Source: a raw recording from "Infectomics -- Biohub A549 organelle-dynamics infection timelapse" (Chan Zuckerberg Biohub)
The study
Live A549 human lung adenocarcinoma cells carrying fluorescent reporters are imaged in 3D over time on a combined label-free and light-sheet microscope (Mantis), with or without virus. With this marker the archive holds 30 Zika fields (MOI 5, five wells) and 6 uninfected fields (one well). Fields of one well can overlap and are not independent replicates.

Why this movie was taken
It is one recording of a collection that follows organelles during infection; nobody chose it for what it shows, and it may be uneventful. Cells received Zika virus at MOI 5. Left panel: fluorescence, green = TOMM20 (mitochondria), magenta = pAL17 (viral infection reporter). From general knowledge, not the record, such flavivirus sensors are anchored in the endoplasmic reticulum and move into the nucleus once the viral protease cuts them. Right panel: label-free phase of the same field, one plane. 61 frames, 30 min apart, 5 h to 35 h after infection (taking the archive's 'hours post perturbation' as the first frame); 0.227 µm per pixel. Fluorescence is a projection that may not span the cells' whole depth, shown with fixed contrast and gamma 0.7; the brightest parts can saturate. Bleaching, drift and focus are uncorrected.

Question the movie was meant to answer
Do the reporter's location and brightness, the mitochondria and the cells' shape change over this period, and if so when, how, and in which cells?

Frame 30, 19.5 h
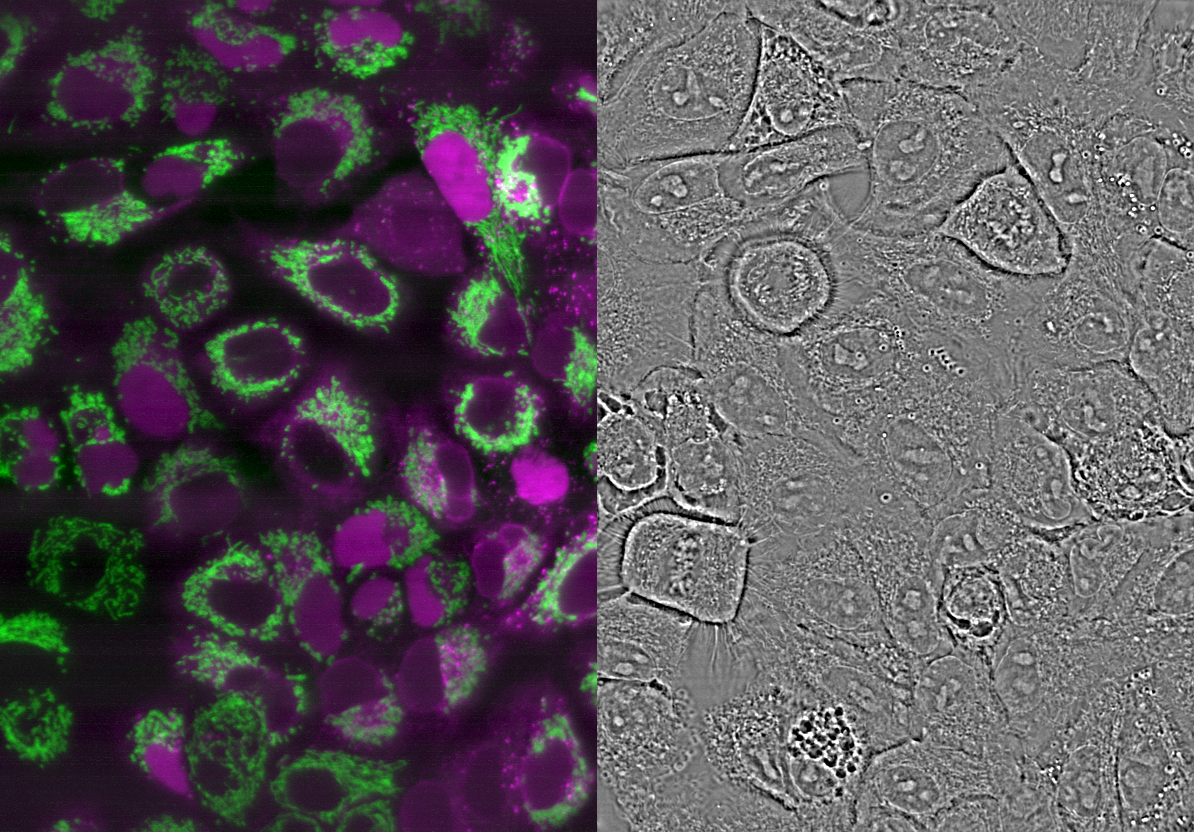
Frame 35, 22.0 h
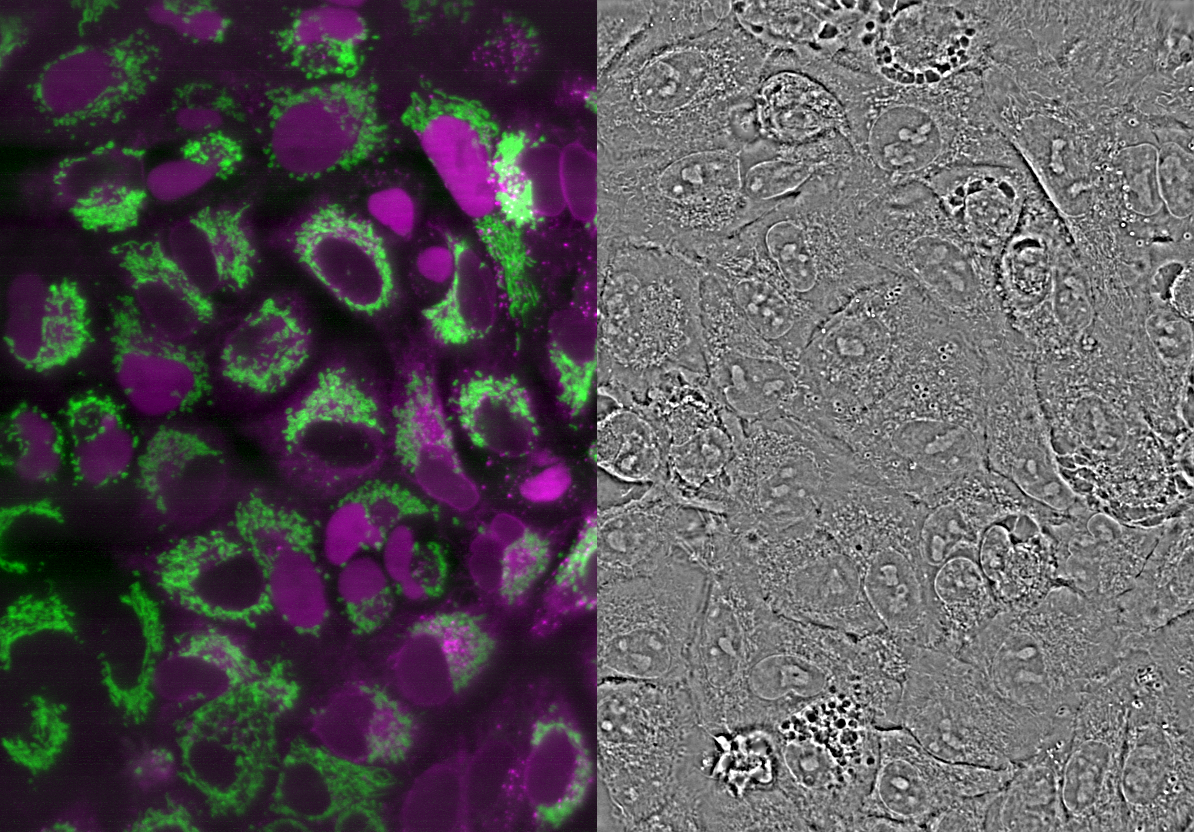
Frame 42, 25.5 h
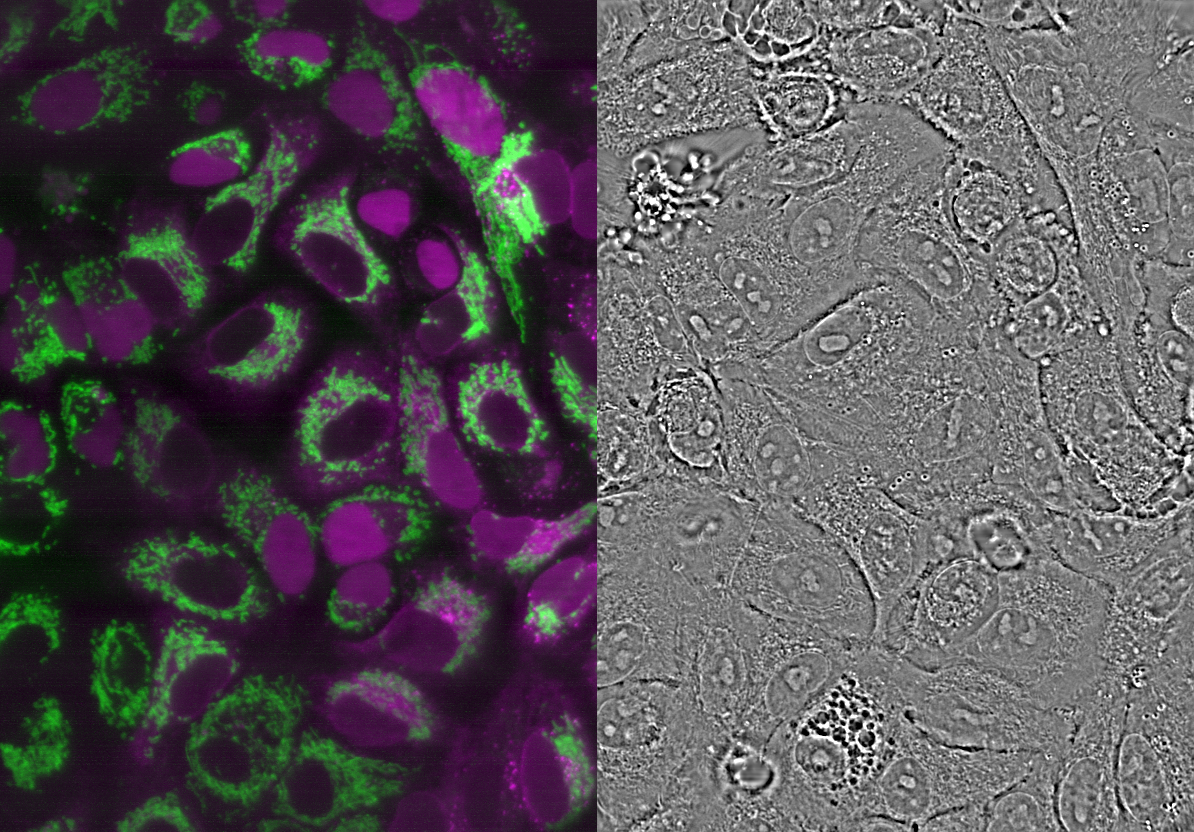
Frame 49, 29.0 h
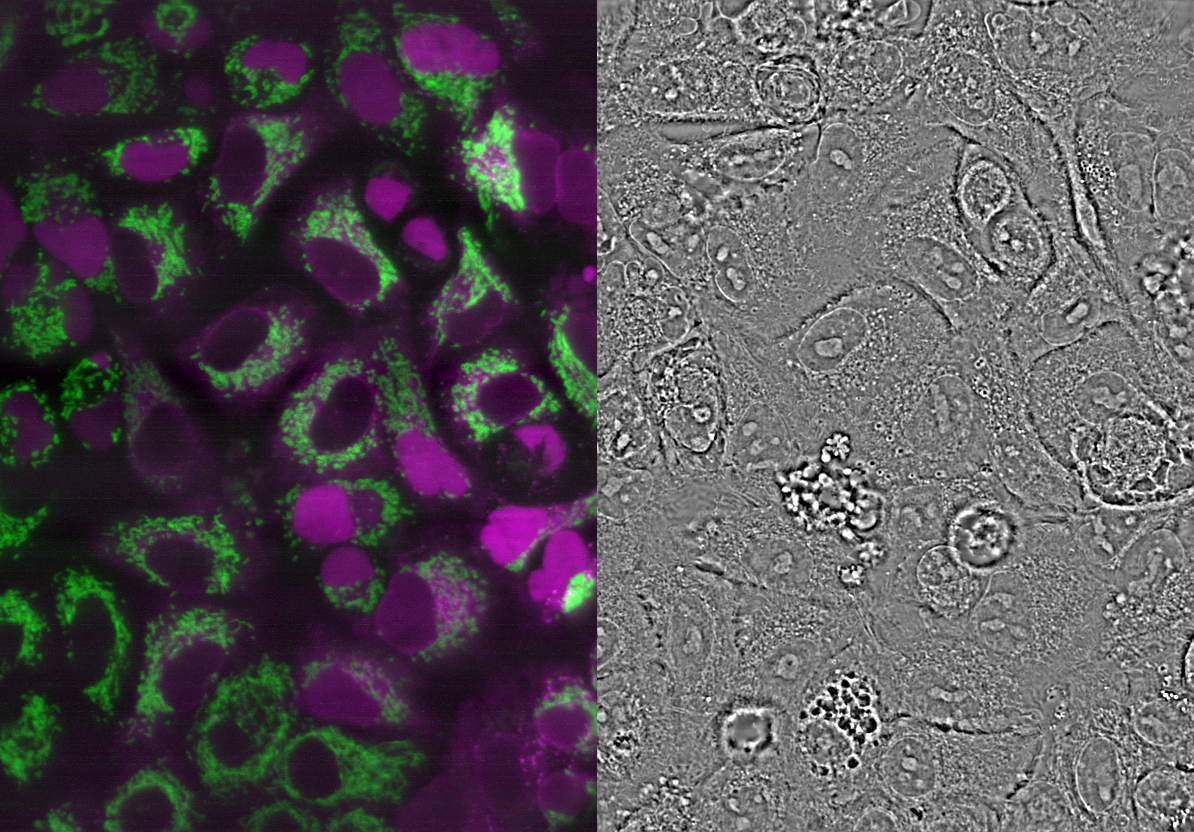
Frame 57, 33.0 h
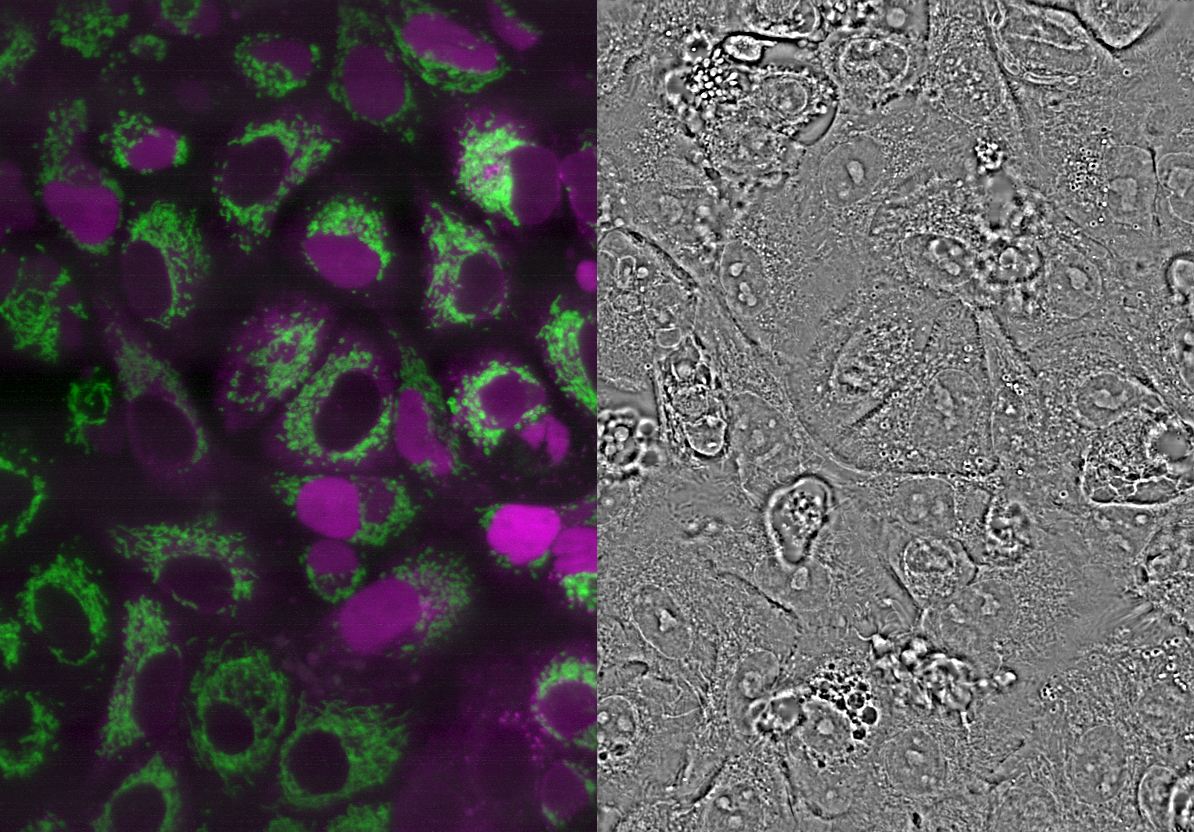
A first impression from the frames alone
A reporter-positive cell divides, both daughters regain nuclear reporter, then die about two hours apart. Seen: the bright nuclear pAL17 disperses through the rounding cell by 19.5 h, two cells are present by 21.0 h, and reporter is concentrated in two small nuclei by 21.5 h. One nucleus loses it by 31.0 h and the other by 33.0 h, leaving debris. Inference: released, soluble reporter passes through mitosis and is re-imported, and the roughly 20 h between first strong release (about 12 h) and death suggests protease activity does not commit a cell to prompt death. The similar death times could reflect inherited viral load. Re-import alone does not prove that infection was inherited.

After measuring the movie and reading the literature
Infection-reporter-positive cell divides; both daughters later die
A Zika-exposed lung cancer cell whose infection reporter had already moved into its nucleus divided, both daughters took the reporter back into their nuclei, and they died about 10-12 hours later and 2 hours apart; in another pair from the same field one sister outlived the other by at least 8 hours.

The assigned event is real. A flat cell with little mitochondrial marker showed nuclear pAL17 from about 10-10.5 h and strongly by 12 h. At 19.0 h its nucleus shrank and dimmed; at 19.5-20.5 h reporter filled a rounded cell; at 21.0 h there were two cells and at 21.5 h two bright nuclei. One daughter was gone at 31.0 h and the other at 33.0 h, each leaving debris in phase while neighbours stayed bright.

Could the processing have made it? Not the division or deaths: single-plane phase shows them independently of the fluorescence projection, loss was abrupt, and almost nothing was saturated. The sums are weaker. The projection may miss part of a tall, rounded cell, bleaching is uncorrected and the signal was already declining, so '74% recovered' is approximate.

Decisive tests are missing: no viral stain, no 3D data, and no test separating carried-over from newly cut reporter. What is seen is dispersal and return, in 4 of 4 recognised reporter-positive divisions: two in this field, one in B2 and one in B4. Two other infected fields, viewed in sampled frames, gave none. Open mitosis with re-import explains this without new cleavage but does not exclude it. Inherited infection and its role in the deaths are inference.

The first reader's interpretation holds in part. This lineage survived 20.5-23 h after release. In a similar A549 Zika reporter line just over half of positive cells died within 16 h and about 80% by 40 h (PMC5850402), so that delay is ordinary. The idea that sisters die together through inherited viral load is not supported. Of four pairs, one died 2 h apart (the index), one was separated by at least 8.5 h, one was cut off by the end of the film (B2), and one is uncertain, about 2-4 h (B4). Among unrelated positive deaths, 6 of 25 same-field pairs were also within 2 h (hand count). Four pairs cannot exclude a weak sister correlation, and the touching sisters may share a local cause.

Reporter loss alone is not death: a B2 cell spread its reporter while phase still showed a nucleus. The index deaths rest on debris. As an aside, one B4 daughter appears to enter a neighbour after division and be degraded there (1 event), resembling mitotic entosis (PMC5505699).

What is left as new is small: following reporter-positive divisions and sister fates. I found no print report of that, but its parts are known.

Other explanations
1) The two bright nuclei come from other cells: <2%; rounding, furrow and daughters are continuous in phase.
2) Reporter newly cleaved in the daughters contributes substantially: about 20%. Total does not exceed the mother's, but the total rises from 720 to 1165 over 3 h, which slow import, flattening into the projected depth or new cleavage would all give.
3) Sister similarity or inherited viral load sets the 2 h gap: about 15%. Against: 1 of 4 pairs clearly discordant, and 6 of 25 same-field pairs of unrelated, phase-judged positive deaths also lie within 2 h (hand count from a check: ends at main 35,54,57; B3 15,28,36,54,55; A3 28,30,42,56; B4 and B3 folder names as below). The folders were other3 = B3 (5 deaths), other4 = A3 or B4 and other5 = B4 or A3 (4 deaths each; other5 ends 42,48,49,51). 24% is no test of one pair, and the deaths are not independent.
4) First death damages the touching sister: about 20%, untested.
5) Division, light dose or crowding killed them: about 15%, untested; small nuclei and transient vacuoles fit.
6) Engulfment of the lower daughter by the neighbour: about 10%. For: neighbour's nucleus and mitochondria curve round it. Against: daughters keep their own outline at frames 46-52 and leave free debris.
7) Reporter leakage without death or mitosis as a false readout: happens at least once (B2 cell at x344,y506: signal spreads from frame 57 while phase still shows a nucleus, a check row 7). Excluded for the index cells because phase shows debris.

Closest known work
Nearest: PMC5850402 (opened, keyword passages): A549 cells with a Zika-protease-cleaved NLS-GFP reporter filmed live. Same: cell line, virus, reporter principle, first translocation from 8-9.5 h, death timed from translocation; more than 50% die within 16 h and about 80% by 40 h, so 20-23 h lies inside the published spread. Left as new: only the following of 4 reporter-positive divisions and their sister fates; the passages read do not follow any division and name mitosis as a future use.
PMC9640912 (opened, keyword): dengue live reporter; the passages returned describe no cell division.
PMC5505699 (opened, keyword): mitotic daughters entering neighbours by entosis; no virus in the passages read.
PMC5180086 (not opened; abstract opening): Zika mitotic abnormalities and death in neural progenitors; here rounding to two cells took about 1.5 h.
PMC6039982, PMC6303304 (not opened; abstract openings): lineage or sister correlations under toxin or drug.
Re-import of soluble NLS proteins after open mitosis is general knowledge; search 39 gave no direct match.

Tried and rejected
First automatic nucleus tracking returned no output. The faster tracker fragments in crowded regions and was used only to nominate 23 abrupt signal losses, judged by eye in phase. As a positive control it found the index mitosis (row 2) and the first daughter's death (row 5), but missed the second daughter's death and the other positive mitoses, so its absences mean nothing. The segmenter slips onto neighbours after each daughter's death and is unreliable before frame 11; unused. B2 was first read as discordant; it is censored and now counted as uninformative. Entosis of the index daughters considered and not favoured. Searches on infection passed through division and on sister death timing under virus found no match.

